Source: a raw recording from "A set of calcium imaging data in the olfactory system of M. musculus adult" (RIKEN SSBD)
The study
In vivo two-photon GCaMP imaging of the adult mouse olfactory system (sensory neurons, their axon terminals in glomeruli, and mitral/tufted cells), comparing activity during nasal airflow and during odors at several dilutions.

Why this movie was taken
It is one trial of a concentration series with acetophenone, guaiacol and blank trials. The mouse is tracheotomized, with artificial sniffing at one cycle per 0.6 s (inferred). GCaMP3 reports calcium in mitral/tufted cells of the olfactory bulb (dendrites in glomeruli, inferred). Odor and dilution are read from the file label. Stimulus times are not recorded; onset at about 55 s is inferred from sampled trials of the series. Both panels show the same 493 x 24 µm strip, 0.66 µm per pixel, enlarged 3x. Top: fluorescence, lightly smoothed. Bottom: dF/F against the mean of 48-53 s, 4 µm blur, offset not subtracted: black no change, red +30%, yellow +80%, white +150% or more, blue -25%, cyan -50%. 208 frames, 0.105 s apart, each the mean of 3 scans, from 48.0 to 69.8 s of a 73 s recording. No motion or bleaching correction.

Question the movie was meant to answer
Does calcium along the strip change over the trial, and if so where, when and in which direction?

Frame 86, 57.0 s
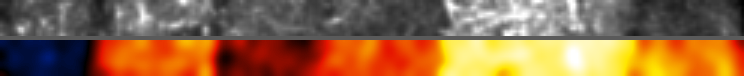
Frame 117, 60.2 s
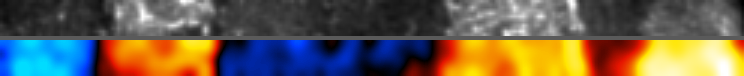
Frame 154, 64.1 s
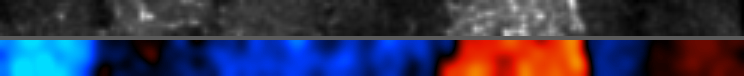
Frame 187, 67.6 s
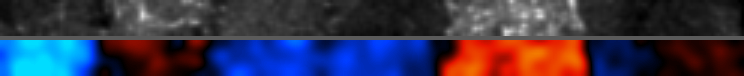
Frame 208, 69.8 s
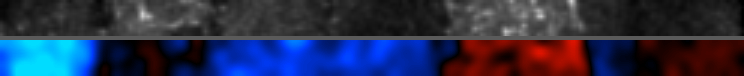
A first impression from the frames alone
The weakest first-wave responder becomes the most deeply suppressed glomerulus and does not recover. Seen: the end patch rises only to about +55% at onset, while the third patch and broad patch pass +100%. It then falls 40-50% below its mean by about 58.3 s, loses its sniff swing and is still there at 69.8 s, about 8 s after the far end drops. Excitation size therefore does not predict suppression depth, which simple use-dependent adaptation would suggest. Inference: guaiacol may block the ongoing airflow or basal activity of this receptor (antagonist or inverse agonist), sensory neurons may enter depolarization block, or neighbours may inhibit the tufts. Since the offset is not subtracted, the true fractional fall may be larger, so much of the resting GCaMP3 signal must depend on calcium.

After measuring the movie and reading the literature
Acetophenone silences the glomerulus with most resting activity
In both acetophenone trials opened from one mouse, one smell-processing unit rose briefly and then lost nearly all of its sniff-locked activity until the end of the excerpt; it also had the most such activity to lose, which may be why its drop looks deepest.

What is missing comes first. The cause of this silence cannot be tested here: there is no sensory-terminal movie, no airflow-off trial, no repeat and only one mouse. A rule linking suppression depth to resting activity also failed my stricter check.

The strip crosses about seven patches of mitral/tufted dendrites, probably separate glomeruli, in a tracheotomized mouse sniffing every 0.60 s. The first reader's sequence is real, but the odor is acetophenone 1:100, not guaiacol.

The end patch rises only 29%, while its first-wave neighbours exceed 110%. It then falls to -45% and its sniff amplitude drops from 14.2 to 0.4, without recovery by 69.8 s. The same happens at 1:2700, so in 2 of 2 acetophenone trials, and in 0 of 3 blank or guaiacol trials. Drift is at most 0.4 pixels and neighbours keep their structure. Averaging and display cannot produce it; colour clipping understates it.

Excitation size does not predict depth: rank correlation 0.07 and 0.00 in the two trials. The end patch did have the largest resting swing of the seven patches in both trials, and it lost nearly all of it. That makes 'deepest' largely a matter of having most to lose, at about 60%. The pooled correlation with resting swing looked strong (-0.75), but in a fixed window it is -0.43 and -0.61 per trial, not significant, and -0.09 and -0.37 without the end patch. This patch also falls more per unit swing (3.2-3.4) than the other silenced patches (2.1-2.8), so extra suppression is possible.

'Weakest responder' is fragile too. In the blank, this patch rises 22% on average at 55.7-57.0 s, far outside its null range, while only two of six others move slightly. The absolute rise in the blank matches that at 1:2700, though 1:100 is larger. Valve flow or trace odor may contribute. Its resting level also differed between trials, so the controls did not start from the same state.

Persistence is the interesting part, but at 1:100 three other patches also keep under 30% of their swing. Only at 1:2700, one trial, does this patch stay at 2% while the others reach 59-121%. Lasting inhibition from those neighbours is then not sufficient, though off-strip inhibitors are unseen. A sensitive receptor driven into adaptation or block, or one antagonized, would fit; the sooner collapse at the lower dose is awkward for both.

The source paper was unavailable and its Fig 6/S6 may plot this series. The nearest paper opened, PMC11908152, already describes excited, suppressed and non-monotonic glomeruli, and PMC6597857 notes the dependence on baseline. What remains new is one persistent case.

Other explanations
1. Receptor antagonism or inverse agonism on airflow/basal drive (about 25%). For: loss of swing to 1-3%, persistence, rise shared with the blank. Against: larger absolute rise at 1:100 than in the blank (1.09 against 0.62), later fall at 1:100 than 1:2700. Untested: needs sensory-terminal imaging and receptor assay; none available.
2. Inhibition from neighbouring glomeruli (about 25%). For: follows strong neighbour excitation in 2 of 2 trials. Against as sole cause: at 1:2700 A stays silent although C, D, F regained 89-119% and E 59% of swing. Weakness: strip shows 7 patches only; off-strip inhibitors are unseen.
3. Use-dependent adaptation scaling with own excitation: disfavoured by peak-depth rho 0.07 and 0.00 per trial, not eliminated. With the gray panel, A's peak-to-floor ratio at 1:100 (6.0) resembles C (5.8) and D (7.5), so A may not be weak in absolute calcium.
4. Focus, drift, bleaching, display (under 3%): checks.
5. Loss of nasal airflow (under 3%): at 1:100 E keeps 0.9 of its swing in the same frames.

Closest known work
NEAREST: PMC11908152 (opened, passages). Same: two-photon mitral/tufted glomeruli, concentration series including acetophenone, excited, suppressed and non-monotonic glomeruli side by side. Differs: awake mice; passages read do not relate depth to a glomerulus's own sniff swing or show silence outlasting odor. Left as new: one airflow-active glomerulus losing nearly all its swing, persisting after neighbours recover at 1:2700 (1 trial).
PMC6597857 (opened, passages): artificial inhalation; says detecting suppression depends on baseline activity, anticipating the main explanation. Differs: cells, slow inhalation, rare suppression.
PMC13116878 (opened, passages): basal glomerular activity is uneven and partly airflow-driven, allowing graded decreases. Differs: ratiometric sensor, awake, no such odor time course.
PMC7198493 (opened, passages): depolarization silencing of sensory neurons lacking OMP; mechanism lead only.
PMC4585128 (opened, passages): 30 s odor lowers later odor responses for minutes through the periphery; resting swing not in passages.
PMC7335155, PMC8085013, opened, passages: mixture interactions. PMC8369031, opened, passages: review. Inagaki et al. 2020 (inhibition in sensory neurons): seen only as a citation, not opened.

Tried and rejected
REJECTED BY OWN CHECK: a general law that depth follows baseline swing. Its pooled r=-0.98 used selected silenced cases and each patch's own minimum; fixed-window, per-trial tests gave P=0.34 and 0.15, and P=0.87 and 0.47 without A.
Drift/focus: at most 0.4 px. Bleaching: blank flat. Saturation, repeats: negligible. Colour-versus-gray extrapolation for the offset: inconsistent between patches and movies, not used; gray-panel ratios are sensitivity checks only.
PROCESSING: averaging 3 scans leaves 5.7 frames per sniff, enough for the swing, and cannot create a lasting fall absent in similarly processed controls. Colour clipping understates depth. Baseline division makes a high-resting patch show small rises; this can create 'weakest responder'. The excerpt hides activity before 48 s and recovery after 69.8 s. A touches the strip's edge, so may be incompletely sampled.
CANNOT BE RUN: sensory-terminal imaging, airflow off, receptor assay, repeats, other mice, off-strip glomeruli. Carry-over: A's rest relative to B is 1.39 (Acp100), 1.42 (Acp2700), 0.67 (blank), 0.74 (Gua300), 0.95 (Gua2700); trial order is unknown, so it is untested, and controls did not start from the same state.

